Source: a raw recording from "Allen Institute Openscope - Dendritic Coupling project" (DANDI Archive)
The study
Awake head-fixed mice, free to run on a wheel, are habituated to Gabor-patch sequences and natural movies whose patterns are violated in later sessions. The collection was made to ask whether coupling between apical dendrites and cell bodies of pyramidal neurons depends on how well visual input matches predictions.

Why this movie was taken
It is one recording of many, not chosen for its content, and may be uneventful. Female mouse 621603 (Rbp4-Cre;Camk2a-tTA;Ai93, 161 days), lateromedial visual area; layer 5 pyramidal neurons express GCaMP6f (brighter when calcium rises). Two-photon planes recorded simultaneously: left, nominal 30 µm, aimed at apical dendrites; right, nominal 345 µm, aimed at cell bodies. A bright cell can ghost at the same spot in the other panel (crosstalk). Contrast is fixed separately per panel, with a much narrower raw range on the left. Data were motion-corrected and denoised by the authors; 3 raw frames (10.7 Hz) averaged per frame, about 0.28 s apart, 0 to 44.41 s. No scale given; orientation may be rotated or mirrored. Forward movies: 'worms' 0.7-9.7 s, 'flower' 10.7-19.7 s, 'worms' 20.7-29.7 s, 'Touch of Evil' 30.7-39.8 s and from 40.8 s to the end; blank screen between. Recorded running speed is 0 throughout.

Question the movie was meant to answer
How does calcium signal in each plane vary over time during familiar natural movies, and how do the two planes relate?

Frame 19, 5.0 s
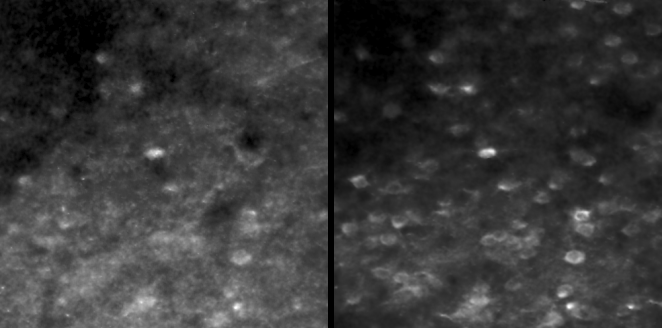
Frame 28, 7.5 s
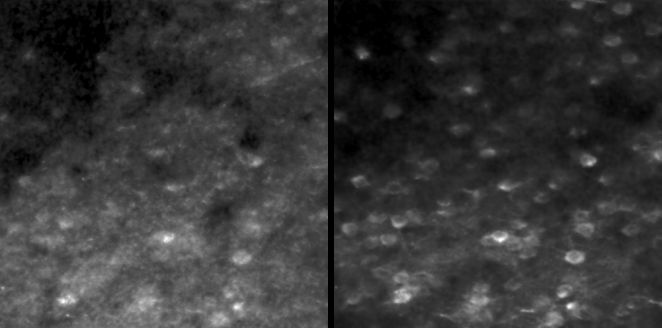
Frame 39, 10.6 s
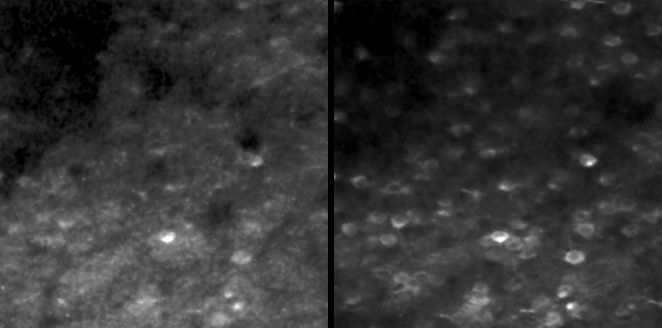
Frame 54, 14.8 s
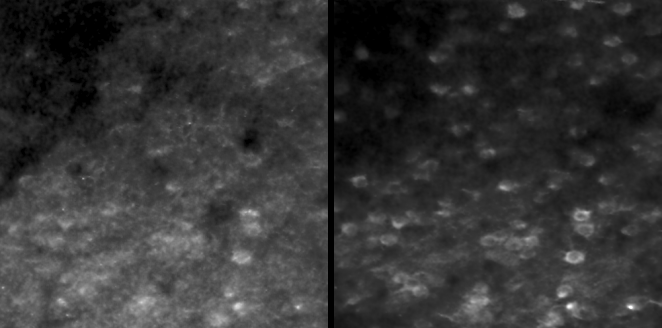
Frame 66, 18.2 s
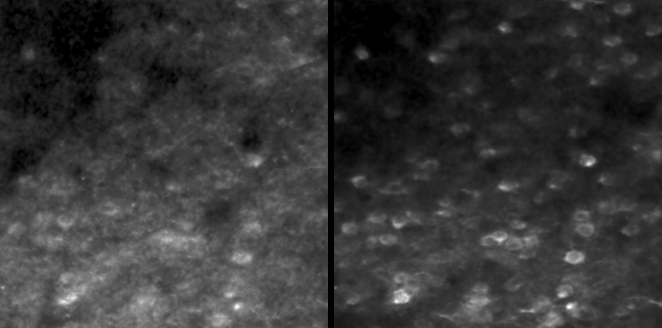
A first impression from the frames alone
A ring-shaped neuron fires 4.2-4.4 s into four showings of three different movies. Seen: the same soma brightens at 5.0, 15.1, 25.1 and 34.9 s, while its touching neighbour does not follow it each time. The intervals are almost the same as the movie cycle. Inference: it may signal time since onset, a common property of the three movies such as a luminance change, learned session timing, or a free-running rhythm near 10 s. A fixed picture is unlikely unless the movies share one at that time.

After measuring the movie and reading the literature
Neurons fire on schedule, whatever movie is labelled
One mouse visual neuron brightened about 4.3 seconds into four of four testable film clips labelled as three different films, and in three mice a minority of cells kept similar times regardless of the film named, so the clips may share events, the cells may mark time, or the labels may be wrong.

The cause cannot be tested here: the films, stimulus log and eye camera were not available. What can be tested is whether the cell does what was claimed, and it does.

A ring-shaped layer 5 cell body brightens in four of four testable showings, at 5.03, 15.08, 25.14 and 34.91 s, 11 to 24 robust SD above baseline. Lags agree within 0.23 s, less than one frame. The touching neighbour barely follows. Motion, repeated frames and neuropil do not explain it, and averaging or denoising cannot create a ten-second recurrence in one soma. One of 94 sites does this (p about 0.001 across sites). It also fires at 3.35 s and weakly in one blank, so it does not mark that moment alone.

The cell is not isolated. Shifting all cells together, so that shared bursts stay intact, 30 of 94 sites repeat across showings against about 5 expected (p 0.002); 38 of 98 and 25 of 156 do so in two other mice; two Gabor clips cut at false cycles show nothing (3 of 113, 7 of 176). In one of those mice four somata burst together near 7 s in all five showings of three labels. The strict form is rarer: 5 of 94, 9 of 98 and 12 of 156 sites keep one lag under every label.

No effect of the recorded movie label was found: same minus different label is +0.10, 0.00 and -0.06, where planted label-specific timing gives 0.53, 0.40 and 0.28. Caveats: choosing repeatable cells favours this outcome, the main movie has one same-label pair, and its interval reaches 0.22. Two main showings match poorly, and in 662470 several pairs, including same-label ones, do not match.

Precise, variable-gain episodes are known when one film repeats (PMC8397750). From established knowledge I expect different films to drive different sequences. I therefore favour the same content on screen, with labels not matching, at about 42%; this is inference, and needs one film to have run in blocks. An event shared by the films, a cycle-locked eye or arousal event, and a film-independent time signal (17-18%) remain. Elapsed-time codes in visual cortex are reported (PMC13496207), but as ramps. Clustering of lags argues against a simple clock, and the same cell has no ten-second rhythm on a Gabor day, where it tends weakly to follow the 1.5-s sequence.

So the locking to showings is seen, in these three clips only; a time signal is not shown. The record and the papers found do not report it. First step: check labels against the stimulus log.

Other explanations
1. Low-level event (luminance, motion) shared by correctly labelled films: about 22%. For: the cell tends to follow the 1.5-s Gabor sequence on day 174 (phase concentration 0.60, 9 peaks, approximate p 0.04, weak), so may be visually driven. Against: would need shared events without detectable movie-specific part. Films not seen.
2. Time since onset or learned timing: about 18%. For: label-independent; lags in 655580 span 0.3-8.8 s. Against: locked cells cluster (7 of 9 strongest at 4.2-5.0 s in the main movie; a group at 6.9-7.2 s in 655580) rather than tile; showings in 662470 fail to match; only 5 of 94, 9 of 98 and 12 of 156 sites keep one lag under every label.
3. Cycle-locked eye movement, pupil, arousal or a rig event: about 13%. For: several cells burst together. Against: wheel speed 0 in the main movie and not visibly cycle-locked in 655580 (coarse bins). Eye data absent, so untested.
4. Free-running rhythm near 10 s: about 3%. No 10-s cycle in this cell on day 174, but fixed cycle length prevents full separation.
5. Chance, motion, splice, crosstalk or processing: about 2%. Averaging 3 frames blurs timing by about 0.3 s and denoising may smooth neighbours in space or time, but neither can make a 10-s recurrence in one soma, and identically processed Gabor clips lack it. The excerpt is the real limit: 4-5 showings from one stretch of each session, so luck of the movie order matters.

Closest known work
Nearest: PMC8397750 (opened at passages): V1 cells have sparse episodes, precise in time, with gain varying over weeks, during one repeated Touch of Evil clip. Same: precise repeatable episodes. Differs: one film, V1. Left as new: absence of a detectable label effect across three named films in 3 clips, which is new only if the labels are right.
PMC13496207 (opened at passages): elapsed-time code from diverse ramps in passive mouse visual and parietal cortex. Differs: ramps after repeated audiovisual stimuli, not sharp bursts within films.
PMC10849505 (opened at passages): stimulus-locked timing and temporally specific grey-period activity after sequence training, V1 layer 2/3. Differs: short trained sequences.
PMC10619982 (opened at passages): movie-fields; visual cortical selectivity survives frame scrambling. Differs: film identity not varied as here.

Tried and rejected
Same 4.3 s lag in other mice: not a top lag. Strict all-showings test at 5 SD: 1 of 94 main, 3 of 98 in 655580, 0 of 156 in 662470, 0 of 275 in day 157, so the sharp form came up in only 2 of 4 natural-movie clips. Following the cell to day 157: registration failed, r 0.23-0.64, with near-equal second peaks; that clip's site detection is unreliable (275 sites, correlations swinging at all lags), so it counts as unusable, not as absence. Following to day 174: shift -12, +3 px, r 0.87-0.92. Null that shifts cells independently overstates population counts, because cells burst together; replaced by joint shifts. Dropping the ten most reliable sites and the population mean: W-F stays 0.38 but W-T is 0.12 and -0.07 in the main movie; 655580 W-T 0.23 for showings 2-3 and 2-4, but showing 1 falls to 0.02-0.07. Running: no obvious locking at 2.2-2.5 s resolution. Not done: dendritic plane beyond the crosstalk copy; film statistics.

